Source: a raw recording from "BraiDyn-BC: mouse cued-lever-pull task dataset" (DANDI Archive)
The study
A shared database linking calcium imaging of the whole dorsal cortex to behaviour while water-restricted, head-fixed mice learn over 15 sessions to pull a lever after a tone for water. The same mice were also imaged at rest and, after training, under anaesthesia with sensory stimulation.

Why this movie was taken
It is one of many recordings, an awake resting-state excerpt from before the first training day; it was not chosen for its content. There are no tones or rewards; the lever is free to pull. Female mouse, 91 days old, VGluT1-Cre::Ai162, with GCaMP6s in excitatory neurons, imaged through the intact skull: population activity, not single cells. Olfactory bulbs at top, visual cortex at bottom, left hemisphere on the left. Left panel: blue-excited fluorescence, fixed contrast. Right panel: blue minus violet dF/F (reduces blood-flow signals; some may remain on vessels), relative to each pixel's 25th percentile in the clip, black -9.1% to white +48.7%. 0 to 59.4 s, 199 frames, 9 raw frames averaged per frame (about 0.3 s). Load-sensor body movement was well above average at about 4-10 s and raised at about 54-58 s; lever pull and lick contact at 57.8 s. Spatial scale not recorded.

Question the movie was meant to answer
How does activity across the dorsal cortex vary at rest, and does it relate to spontaneous movement?

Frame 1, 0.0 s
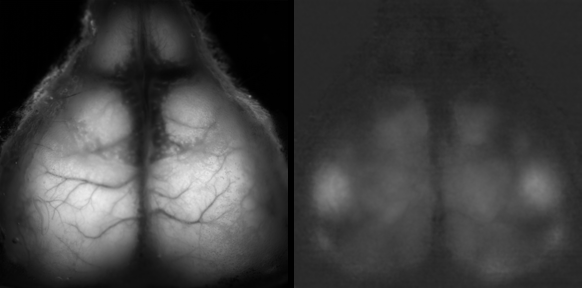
The system is the dorsal cortex of an awake mouse, whose two hemispheres run from the frontal motor areas behind the olfactory bulbs, through somatosensory cortex, to visual cortex at the back. Excitatory neurons carry GCaMP6s, which brightens when spiking and synaptic input raise calcium. Each patch sums many cell bodies and much neuropil, and the indicator's slow decay means it reflects roughly the last second or so of activity. In other widefield work, thalamic input, callosal and long-range cortical connections and arousal neuromodulators coordinate these areas, and spontaneous movement often engages much of the cortex. The recording asks how that activity fluctuates without tones or rewards, and whether it follows the animal's own movements.

Right now, activity is regional rather than global. Paired lateral patches, probably whisker (barrel) somatosensory cortex, stand well above their baseline, while medial frontal and parietal areas are only modestly raised and the olfactory bulbs stay near baseline. The near mirror symmetry suggests shared input or callosal coupling. Whisking could be driving the patches, but whiskers are not seen and the reported body-movement bout has not begun, so internally generated activity is equally possible. The fluorescence panel mainly shows resting indicator brightness, shadowed by surface vessels and the midline sinus.

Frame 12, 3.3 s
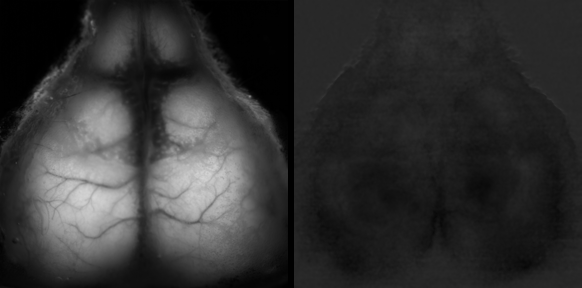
The cortex moves through several activity patterns in about three seconds, then falls almost everywhere into a lull. The presumed barrel patches are joined by frontal motor areas by 0.6 s, then give way around 1.2 s to an anterolateral frontal-to-sensory band and posterior visual and midline areas. At 1.8 s the barrel and medial frontal areas are strong again. Activity spreads more evenly by 2.1-2.4 s, but anterolateral frontal cortex then rises once more, at 2.7 s, and is the last area to fade. Each pattern is roughly mirrored across the hemispheres, which strengthens the case for shared thalamic drive or callosal coupling.

By 3.3 s nearly all of the cortex lies slightly below its own baseline, by about 3%, lowest in medial parietal and probably trunk or limb somatosensory cortex. Excitatory populations have probably reduced their firing together, with GCaMP6s decay smoothing the fall; residual blood-flow or motion signal could deepen it. These swings precede the reported movement bout, so they do not require large body movements, though whisking or subtle movements remain possible. The lull comes just before that bout, but one instance cannot link them.

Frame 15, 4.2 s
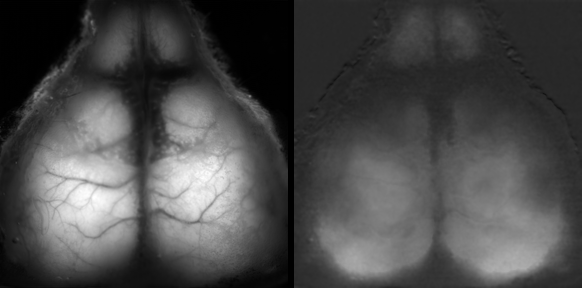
The cortex leaves its lull and shifts its balance from front to back within about a second, just as the reported movement bout begins. Frontal motor and presumed barrel areas rise first, at 3.6 s, on both sides, with barrel cortex stronger on the left, repeating their earlier pairing. By 3.9 s the rise is broad and more even. At 4.2 s visual cortex jumps to about 25-30% above baseline within a single 0.3 s step, together with the medial parietal and presumed limb and trunk somatosensory areas that were lowest in the lull. Only anterolateral frontal cortex fades; barrel and medial frontal cortex hold their modest level, so activity is added at the back more than handed over from the side.

The limb and trunk signal fits touch and proprioceptive feedback from a moving body, and the visual signal fits the arousal-linked gain seen in other mice, though neither cause is measured here. The olfactory bulbs also rise, possibly with sniffing. Relief-like edges along the hair and skin suggest a small displacement, so some of the signal could be motion, but the smooth, regional pattern argues for mostly neural activity. The frontal and barrel rise may reflect preparation or whisking, yet similar patterns occurred earlier without the bout.

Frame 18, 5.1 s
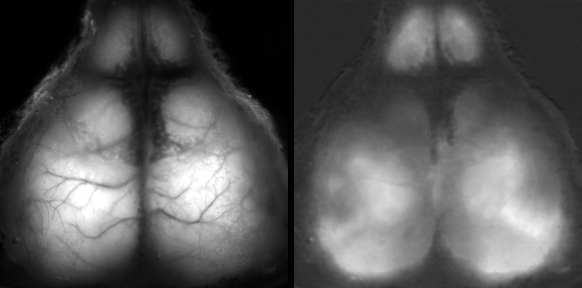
The cortex moves into a strong, sustained, mostly posterior activation as the reported movement bout continues. Visual cortex gains most of its rise by 4.5 s, while presumed limb and trunk somatosensory cortex keeps climbing to 5.1 s in both hemispheres, as expected if touch and proprioceptive input continue and GCaMP6s sums successive spikes. Medial frontal cortex rises only modestly, so this is not a uniform brain-wide increase.

The hemispheres are no longer closely matched. The right hemisphere develops an intense band between somatosensory and visual cortex, probably posterior barrel or higher visual/parietal cortex, with a weaker counterpart on the left. One-sided whisker or limb input could explain this.

The olfactory bulbs climb steeply until 4.8 s, then stay high. Mitral and tufted cells, which express VGluT1, are the likely source; sniffing is plausible but unmeasured. Displacement edges at the skin weaken while activity grows, making motion a poorer explanation. The late midline brightening lies over the sinus and may be partly vascular.

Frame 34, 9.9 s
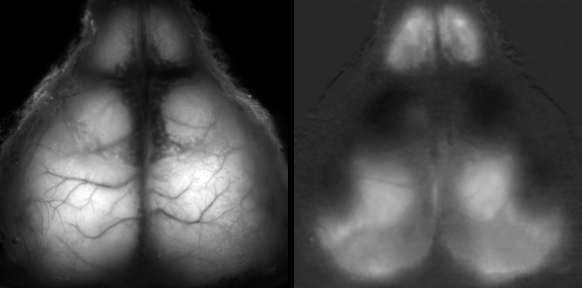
The cortex goes from a near-global activation to a sharply divided state as the reported movement bout runs its course. By 6.0 s frontal motor areas join the posterior activity, and a focus in the left anterior somatosensory cortex, possibly forelimb, peaks. Frontal activity then wanes from 6.6 s while presumed limb and trunk cortex stays high, as continuing body feedback would predict.

The band between somatosensory and visual cortex becomes stronger on the left from 6.6 s and stays near the top of the display range there until about 8.7 s, while its right counterpart declines steadily from about 48% to 34%. The bias thus switches sides once and holds; one-sided limb or whisker input that changes side is possible.

By 9.0 s anterolateral frontal cortex falls below its baseline on both sides, and by 9.9 s lateral face and barrel cortex has lost its activity and sits at about baseline. Limb, trunk and visual cortex and the olfactory bulbs remain raised. Excitatory firing has probably dropped in the frontal and lateral areas, through lost drive or local inhibition. How far it dips below rest is uncertain, because frontal fluorescence itself is only back to about its baseline and the blood-flow correction supplies the negative excursion; the mirrored regional borders still favour a neural origin for the drop. The fluctuating midline streak follows the sinus and is probably vascular or motion-related.

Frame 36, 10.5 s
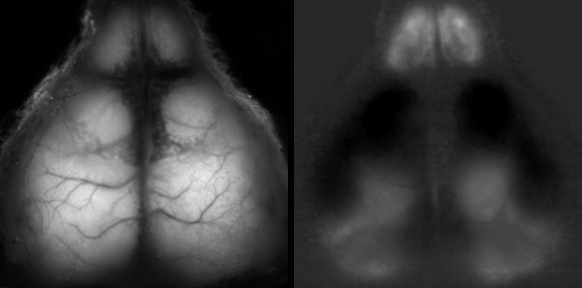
The cortex shuts down as a whole around the reported end of the movement bout, and the olfactory bulbs follow more slowly, losing about a quarter of their signal. Limb, trunk and visual cortex lose well over half of their remaining signal in about 0.6 s. That is close to the pace of GCaMP6s decay in other mice, whose half-time is about 0.4-0.65 s (PMC4177405), so excitatory firing there probably dropped sharply rather than tapering. Loss of body feedback and waning arousal would both do this.

Limb and trunk patches, the right slightly stronger, outlast their surroundings, while the medial strip between them, probably retrosplenial cortex, falls to about or below baseline. Anterolateral frontal cortex, already low, sinks to the bottom of the display range, joined by a continuous lateral face and barrel band on both sides. This resembles the lull before the bout but starts at the front and sides. The depth of this frontal and lateral trough is uncertain: the fluorescence itself falls only about 2-3% below its baseline, and the rest comes from the blood-flow correction, as a local fall in blood absorption or over-subtraction would give. The bulbs' persistence suggests partly separate drive, perhaps continued sniffing.

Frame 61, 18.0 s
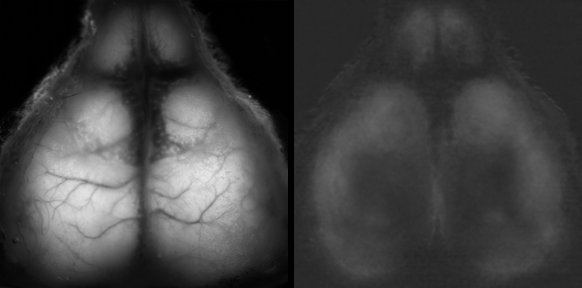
The cortex bottoms out after the movement bout, then returns in steps to brief, spontaneous activations with no large body movement reported. The trough is deepest around 11.1-11.4 s, when even limb, trunk and visual cortex touch or dip below baseline. By 12.0 s anterolateral frontal cortex is back above baseline, limb and trunk cortex lights up again, more on the left, and the lateral face and barrel band has climbed to about baseline. That band then sinks again by 12.6-12.9 s while frontal cortex fluctuates, so excitatory drive there is withdrawn twice; a single slow blood-volume residue would not come and go so quickly.

At 14.4 s nearly the whole cortex is raised on both sides, then falls to about baseline by 15.6 s. The bulbs rise a little too, peaking a fraction of a second after the cortex, so a shared arousal or neuromodulatory input with a sniff is as plausible as a thalamic one.

Anterolateral frontal cortex rises next, at 16.8 s, and by 18.0 s frontal motor and lateral face and barrel cortex form a mirrored arc around quieter limb and trunk areas. This nearly reverses the late-bout pattern. Whisking or orofacial movement could contribute, unseen. Apart from that small rise, the bulbs decline over several seconds to about 2-4% above baseline, consistent with sniffing subsiding.

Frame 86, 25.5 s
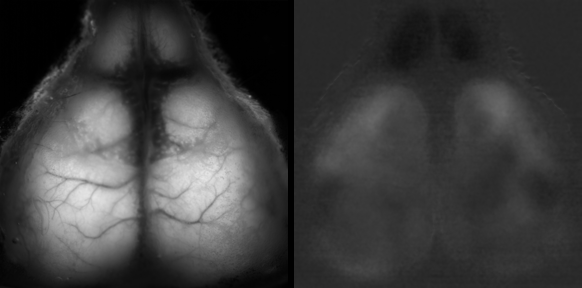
The cortex keeps producing short activations separated by lulls, switching which areas lead, with no large movement reported. The frontal and lateral arc first strengthens, with presumed barrel and medial frontal cortex brightest at 18.6 s, then collapses to about or below baseline by 19.2-19.5 s. Only a left lateral patch, probably barrel cortex, is modestly active at 20.1-20.4 s. At 21.3 s most of the cortex rises, least in frontal areas, and by 21.6 s presumed anterior limb cortex, stronger on the right, stands out with visual cortex and the olfactory bulbs while frontal cortex is already quiet. A small posture change or brief arousal with sniffing could drive this, but spontaneous activity is also possible.

A cortex-wide lull follows at 22.2-23.1 s, deepest in frontal and anterior somatosensory areas. Frontal cortex answers at 23.4 s and visual and probably retrosplenial cortex at 23.7 s, a brief front-to-back sequence. Face and anterior somatosensory cortex dips again at 24.3 s while visual cortex stays up, then nearly everything rises at 24.9 s and contracts by 25.5 s to a mirrored anterolateral frontal and face arc. Shifting drive or local inhibition could favour one network at a time, though the networks clearly overlap.

The bulbs surge at 21.3-21.9 s, then stay below baseline from 23.4 s through these frontal activations, so their drive is at least partly separate from frontal cortex.

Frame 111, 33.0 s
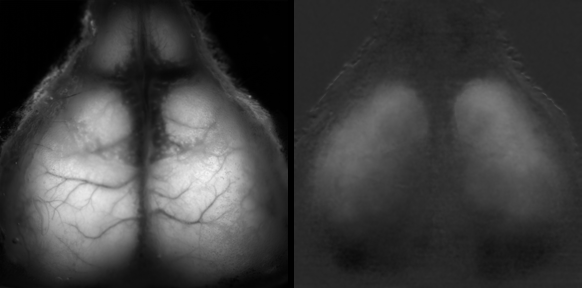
The cortex keeps switching between mainly posterior and frontal-lateral activity, still with no large body movement reported. Presumed limb and trunk cortex leads a broad posterior rise at 26.7 s and stays selectively active to 27.3 s before fading by 27.9 s. Almost the whole cortex then falls about 5% below baseline at 28.2 s, lowest in probably retrosplenial and visual cortex. By 28.8-29.1 s it recovers, and the right posterior barrel or higher visual/parietal band becomes strongest, with weaker foci on the left, while the olfactory bulbs surge and stay up to 29.4 s. Anterolateral frontal and face cortex is up at 30.6 s while limb, trunk, parietal and visual cortex sits well below baseline. After another lull at 31.8 s, which is mild in frontal and deeper in lateral and posterior cortex, a mirrored arc from frontal motor to barrel cortex builds from 32.1 s and is strong at 33.0 s. Visual cortex starts the arc deeply low and remains the lowest area.

Competing drive or local inhibition could explain this opposition. Bulb signal rises with or just after posterior cortex and is low when frontal cortex is active, so sniffing or arousal may link bulbs and posterior areas. Skin displacement edges accompany both frontal activations. They could mark small facial or postural movements, but the shift is tiny and could instead come from image alignment following the change in cortical brightness.

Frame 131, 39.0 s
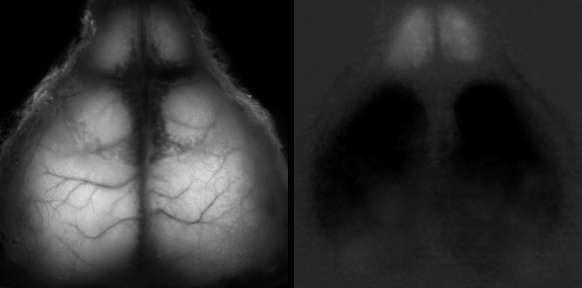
The cortex goes from a paired whisker-like network to its deepest frontal shutdown since the movement bout, with no large body movement reported. The mirrored arc gives way at 33.6 s to limb, trunk and visual cortex, returns more weakly from 34.2 to 35.1 s, then narrows by 36.0 s to presumed barrel cortex and a more medial frontal motor focus in each hemisphere. The pairing lasts about a second and shifts from slightly left to right. Whisker sensory and motor cortex are reciprocally connected in mice, so whisking or spontaneous activity in that loop could drive it.

By 38.1 s the olfactory bulbs surge with visual and posterior barrel or parietal cortex as frontal cortex dips. At 39.0 s posterior cortex has fallen to about or below baseline, and frontal and lateral sensory areas reach the bottom of the display range, but the bulbs stay high, which argues against a global illumination change. Frontal fluorescence itself falls about 6%, more than after the movement bout, so the blood-flow correction explains only part of this trough. Excitatory firing has probably dropped through lost drive or local inhibition, perhaps with a sniffing-linked arousal shift. Such a trough evidently does not require a preceding large movement.

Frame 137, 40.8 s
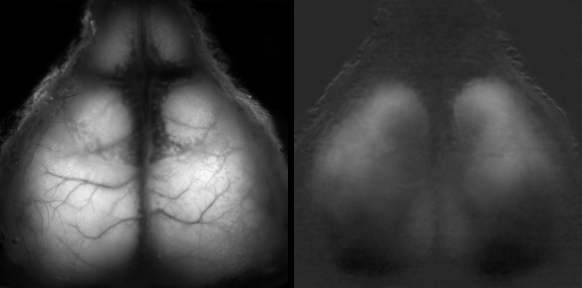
The cortex flips from its frontal trough to a frontal-lateral activation within about two seconds, with anterolateral frontal and face cortex leading. These areas jump from the display floor to above baseline in a single 0.3 s step at 39.3 s, on both sides, while medial frontal cortex is still low and posterior cortex is sinking. So brisk a reversal suggests synchronous excitatory recruitment, and makes slow blood-volume residue a weak explanation for most of the trough.

The olfactory bulbs fall to near baseline by 39.6 s, again opposite to frontal cortex. By 39.9 s the arc reaches presumed barrel cortex, more strongly on the left; it then contracts to anterolateral frontal and face cortex and strengthens again by 40.8 s. Skin displacement edges reappear with the rebound. A small facial or postural movement is possible, but the shift is tiny and could come from image alignment following the brighter frontal cortex.

Visual cortex is lowest at 40.5 s and still low at 40.8 s, yet the medial strip beside it, probably retrosplenial cortex, is near or slightly above baseline, so posterior cortex does not act as a single unit.

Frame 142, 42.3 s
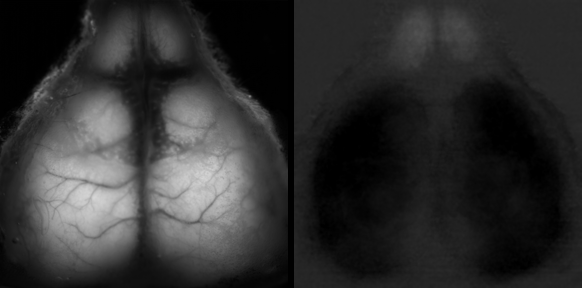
The cortex ignites almost everywhere at once and then shuts down within about a second, with no large body movement reported. Visual cortex, lowest at 40.8 s, rises with medial and probably retrosplenial cortex by 41.1 s while frontal areas are still active, so the two networks briefly overlap instead of opposing each other. A shared thalamic or neuromodulatory input could do this; the bulbs barely change, which argues against an illumination flash.

The activation has mostly faded by 41.4 s, with traces in visual and medial posterior cortex. Frontal signal loses about three quarters of its height in 0.3 s, faster than the GCaMP6s half-decay of about 0.4-0.65 s in other mice (PMC4177405). Firing must have stopped abruptly, and probably dropped below its resting level so that calcium present at baseline drained too. The trough then deepens through 42.3 s, most in frontal, face and barrel cortex on both sides. Here the fluorescence falls as far before blood-flow correction as after it, so the trough is not made by the correction. Coming about three seconds after the last trough, it suggests recurring synchronous swings, as in quiet wakefulness in other mice.

The olfactory bulbs rise only as the cortex falls, peaking at 41.7 s and remaining raised, so they follow the posterior rise instead of matching it.

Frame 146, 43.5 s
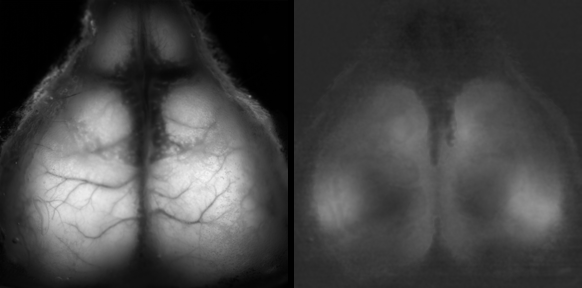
The cortex rebounds from its trough and within about a second settles into a paired whisker-like network, again with no large body movement reported. Anterolateral frontal and face cortex leads at 42.6 s on both sides while visual and posterior barrel cortex is still deeply low, repeating the exit from the last trough. Skin displacement edges return with it; they may mark a small facial or postural movement at each rebound, or only image alignment following the front-to-back brightness change.

That first activation weakens by 42.9 s as posterior cortex recovers. Medial frontal and probably retrosplenial cortex are raised by 43.2 s, with left barrel cortex starting; by 43.5 s presumed barrel cortex is strong on both sides, slightly more on the right, alongside medial frontal foci near the midline. This fits the reciprocal whisker sensory-motor loop, driven by unseen whisking or spontaneously.

Trunk and adjoining parietal cortex lags in both hemispheres, so recruitment is selective. The olfactory bulbs drop close to baseline at once, then below it, again opposing frontal cortex.

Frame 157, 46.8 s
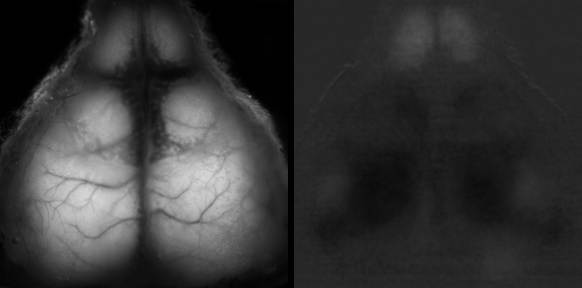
The cortex moves from the paired whisker-like network through a broad posterior activation into a trough, again with no large body movement reported. Presumed barrel and medial frontal foci fade together after 44.1 s, as expected of a coupled sensory-motor loop, and activity evens out by 44.7 s. At 45.0 s right limb and trunk cortex and the right posterior barrel or parietal band stand out within a broad bilateral rise, so one-sided touch or posture input is possible.

That rise fades by 45.3-45.6 s to a weak anterolateral frontal-to-face arc. Visual and probably retrosplenial cortex come back briefly at 45.9 s, then posterior and midline cortex drops first, and by 46.5 s the arc with presumed barrel cortex is again all that is active. It is gone by 46.8 s. The trough is deepest in limb, trunk and parietal cortex while barrel cortex stays near baseline, resembling the 3.3 s lull more than the recent frontal troughs; which areas lose drive evidently varies.

The bulbs climb to 46.2 s and stay up while that arc persists, so their opposition to frontal cortex is only a tendency.

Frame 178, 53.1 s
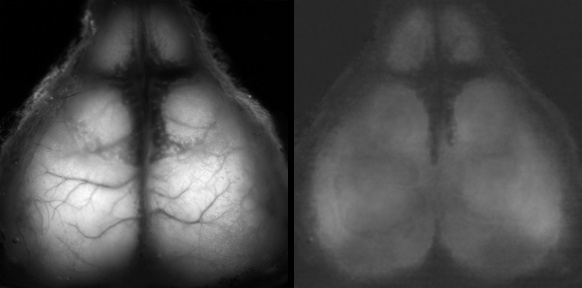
The cortex passes through repeated barrel-frontal pairings and two more lulls to a near-global activation, about a second before body movement is reported to rise. Already at 47.4-47.7 s presumed barrel and medial frontal cortex are strongly active on both sides while limb, trunk and visual cortex sit well below baseline, the sharpest such contrast here. At 48.0 s medial frontal, probably retrosplenial and medial visual cortex join as a mirrored strip. Barrel and frontal areas dominate again at 48.9 s, activity shifts to visual and medial posterior cortex by 50.1 s as frontal cortex dips, and a weaker barrel-frontal pairing returns by 51.0 s. Recurring sensory-motor loop activity or unseen whisking might produce these pairings.

Nearly the whole cortex falls below baseline at 51.9 s. From 52.2 s frontal and posterior barrel areas recover, but lateral visual cortex stays behind and deepens to 52.5 s on both sides, probably through locally withheld drive or inhibition. By 53.1 s almost everything is raised, most in the lateral and posterior barrel or parietal band, and visual cortex has recovered.

The olfactory bulbs join in, so arousal with sniffing is plausible. The anterior midline sinus rises much less, arguing against an illumination change. Movement preparation is possible, but similar activations occurred without reported movement.

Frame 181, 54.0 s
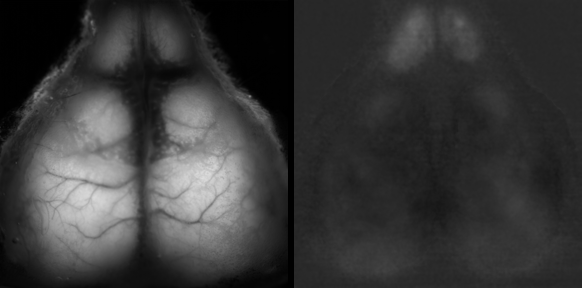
The cortex shuts down from front to back in under a second, around when body movement is reported to rise. Frontal motor and face cortex lose signal first, by 53.4 s, while visual cortex still gains and the right posterior barrel or parietal band stays strong. By 53.7 s frontal areas are close to baseline, and by 54.0 s most of the cortex is at about baseline, lowest in right lateral and midline posterior, probably retrosplenial, cortex. This is a return to rest rather than a deep trough. Average signal drops by about two thirds in 0.3 s, somewhat faster than GCaMP6s decay alone would give in other mice (PMC4177405), so excitatory firing probably fell abruptly and briefly below its resting rate.

The olfactory bulbs surge at 53.4 s and outlast the cortex, as in earlier troughs; a sniff-linked arousal shift is plausible. Skin displacement edges could mean that movement has begun, but similar small shifts accompany many changes in the front-to-back balance of activity. The movement record is reported in two-second steps, so the order of this shutdown and movement onset cannot be settled. Faint paired anterolateral frontal foci at 54.0 s resemble the start of earlier rebounds.

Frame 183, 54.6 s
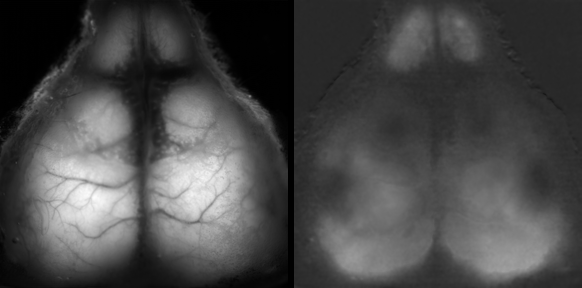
The posterior cortex reactivates within 0.6 s of the shutdown, as reported body movement rises. Visual cortex gains strongly on both sides by 54.3 s, along with the right posterior barrel or parietal band. By 54.6 s presumed limb and trunk cortex has formed clear patches in each hemisphere and visual cortex is stronger still, while the olfactory bulbs stay high. Touch and proprioceptive feedback plus arousal-linked visual gain would fit, as in the first bout, though neither is measured.

Recruitment is selective: two frontal motor foci and a lateral patch, probably part of barrel cortex, stay near baseline in each hemisphere while their surroundings rise. Weaker drive or local inhibition could spare them. Skin displacement edges strengthen slightly in the same direction as in the first bout, consistent with real movement, but the mirrored regional pattern argues against motion alone.

The faint anterolateral frontal foci do not grow into a rebound.

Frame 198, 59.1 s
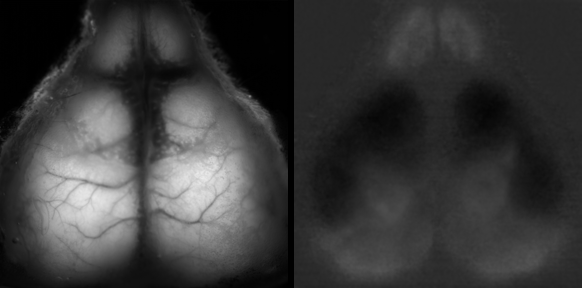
The cortex repeats the sequence of the first movement bout: posterior activation, then a frontal and lateral shutdown that limb, trunk and visual areas outlast. Visual cortex and the right posterior barrel or parietal band peak around 55.2 s, when frontal areas rise only modestly, and limb and trunk cortex peaks just after. Visual cortex reaches the same height as in the first bout although the reported movement is only about a third as strong, so its drive may follow arousal more than movement size. By 56.1 s limb, trunk and visual cortex and the olfactory bulbs stay high while frontal motor cortex is at or slightly below baseline, as body feedback plus arousal could produce.

The frontal and barrel foci spared at 54.6 s become paired troughs by 57.0 s, so this presumed whisker network also falls together, probably through shared loss of drive or local inhibition. In other mice, running likewise depolarises limb sensorimotor cortex and hyperpolarises barrel cortex (PMC5883328).

Just after the reported lever pull and lick, at 57.9-58.2 s, a brief rise appears almost everywhere, strongest in visual and posterior barrel or parietal cortex with limb and trunk cortex, smaller in barrel cortex and least in frontal motor cortex, with a bulb rise. Touch, orofacial input or arousal could contribute, but one event cannot show it. By 59.1 s a frontal-to-barrel trough returns on both sides, resembling 9.9 s, and the bulbs decline. Two similar bouts strengthen the link to movement, though comparable patterns also occurred without it.

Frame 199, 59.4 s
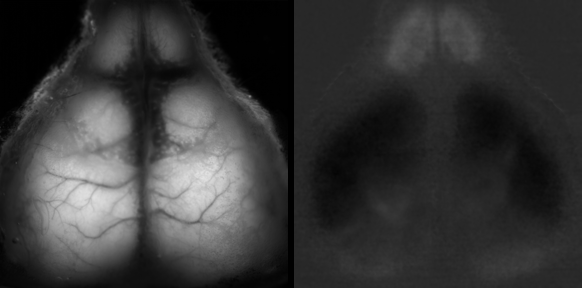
The cortex completes its shutdown about a second and a half after the reported movement rise ends, repeating the end of the first bout at 10.5 s. Limb, trunk and visual cortex lose most of their remaining few percent of signal within 0.3 s and settle near baseline. Excitatory firing there probably stopped, perhaps as body feedback and arousal waned; the remaining signal is too small to time that stop against GCaMP6s decay. A trace in left limb or trunk cortex outlasts its surroundings, whereas the right side lasted longer before.

The frontal and barrel troughs form a continuous mirrored arc, suggesting shared loss of drive or local inhibition. As after the first bout, the fluorescence itself falls only about 1-3% there and the blood-flow correction supplies the rest, so the depth is uncertain. The olfactory bulbs hold their low, slightly raised signal as the cortex falls, so global dimming is unlikely.

Both bouts thus brought posterior activation, then frontal-lateral shutdown and posterior collapse. Similar swings without reported movement suggest that movement engages ongoing dynamics; two bouts cannot establish cause.

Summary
Excitatory neurons across the dorsal cortex are coupled by thalamic, callosal and long-range cortical connections and tuned by arousal, as known from other work. GCaMP6s reports their pooled recent activity. Here that activity moved through mostly mirrored regional patterns lasting about a second or less. Presumed barrel cortex was active at 0.0 s, and a broad lull followed at 3.3 s. During the first movement bout, visual and presumed limb and trunk cortex rose strongly (4.2-6.0 s). Frontal and lateral areas then lost their activity, and by 10.5 s they lay below baseline while posterior areas were collapsing, reaching baseline by about 11 s. Without large reported movement, the cortex alternated between posterior and frontal-lateral activation, with paired barrel-frontal activity (36.0, 43.5, 47.4 s), near-global activations (14.4, 24.9, 41.1 s), cortex-wide lulls (28.2, 51.9 s) and deep frontal-lateral troughs (39.0, 42.3 s). A broad activation at 53.1 s and a brief return to baseline came around the start of the second bout, which repeated the first's posterior rise, frontal-lateral shutdown and posterior collapse (54.3-59.4 s). Shifting excitatory drive, local inhibition or both probably produced these switches.

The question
This movie answers partly. It clearly shows that resting activity varies by region and within a second, mostly symmetrically: compare barrel patches at 0.0 s, near-global activation at 53.1 s and the frontal-lateral trough at 39.0 s. The link to movement is suggestive and regional. Across two-second steps, limb, trunk and visual activity followed the load-sensor signal closely (correlation above 0.9, carried by the two bouts), whereas anterolateral frontal activity did not (0.14). In a resting clip from another mouse of this dataset, limb-trunk and visual activity likewise rose with movement and frontal activity fell; in a third mouse frontal cortex rose weakly instead. Both bouts here ended in a frontal-lateral trough (10.5 and 59.4 s). Yet troughs as deep (39.0, 42.3 s) and broad activations (14.4, 41.1 s) came without large reported movement, and the two-second movement record cannot show whether the drop at 54.0 s preceded the second bout. Two bouts, unseen whisking and sniffing, and possible residual blood-flow or motion signal prevent any causal claim.

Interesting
1. The olfactory bulbs often stay active while the cortex shuts down (10.5, 39.0, 53.7 s), though they rise with the cortex at 53.1 s and slightly at 14.4 s. At rest they tend to follow visual cortex by a fraction of a second and to oppose frontal cortex. Sniffing or an arousal shift could excite the bulbs as cortical drive drops. The dissociation is clear; its cause is uncertain. Recording respiration and pupil, and blocking the nostrils, would test this.

2. Frontal and lateral sensory cortex falls together as one mirrored arc, sometimes while limb, trunk and visual cortex stays active (10.5 s). Shared loss of thalamic drive or recruited inhibition could do this. I am fairly confident of the pattern, less of its depth: after the movement bouts the fluorescence itself dips only 1-3% and the blood-flow correction supplies the rest, whereas at 42.3 s the fall is present without correction. Imaging inhibitory neurons, recording spikes, and GCaMP-negative controls would separate these.

3. Presumed barrel cortex and medial frontal foci brighten together (36.0, 43.5, 47.4 s) and dim together (57.0 s), suggesting a whisker sensory-motor loop. Confidence is moderate, since areas were not mapped here. Whisker video, sensory mapping in this mouse, and silencing one node would test it.

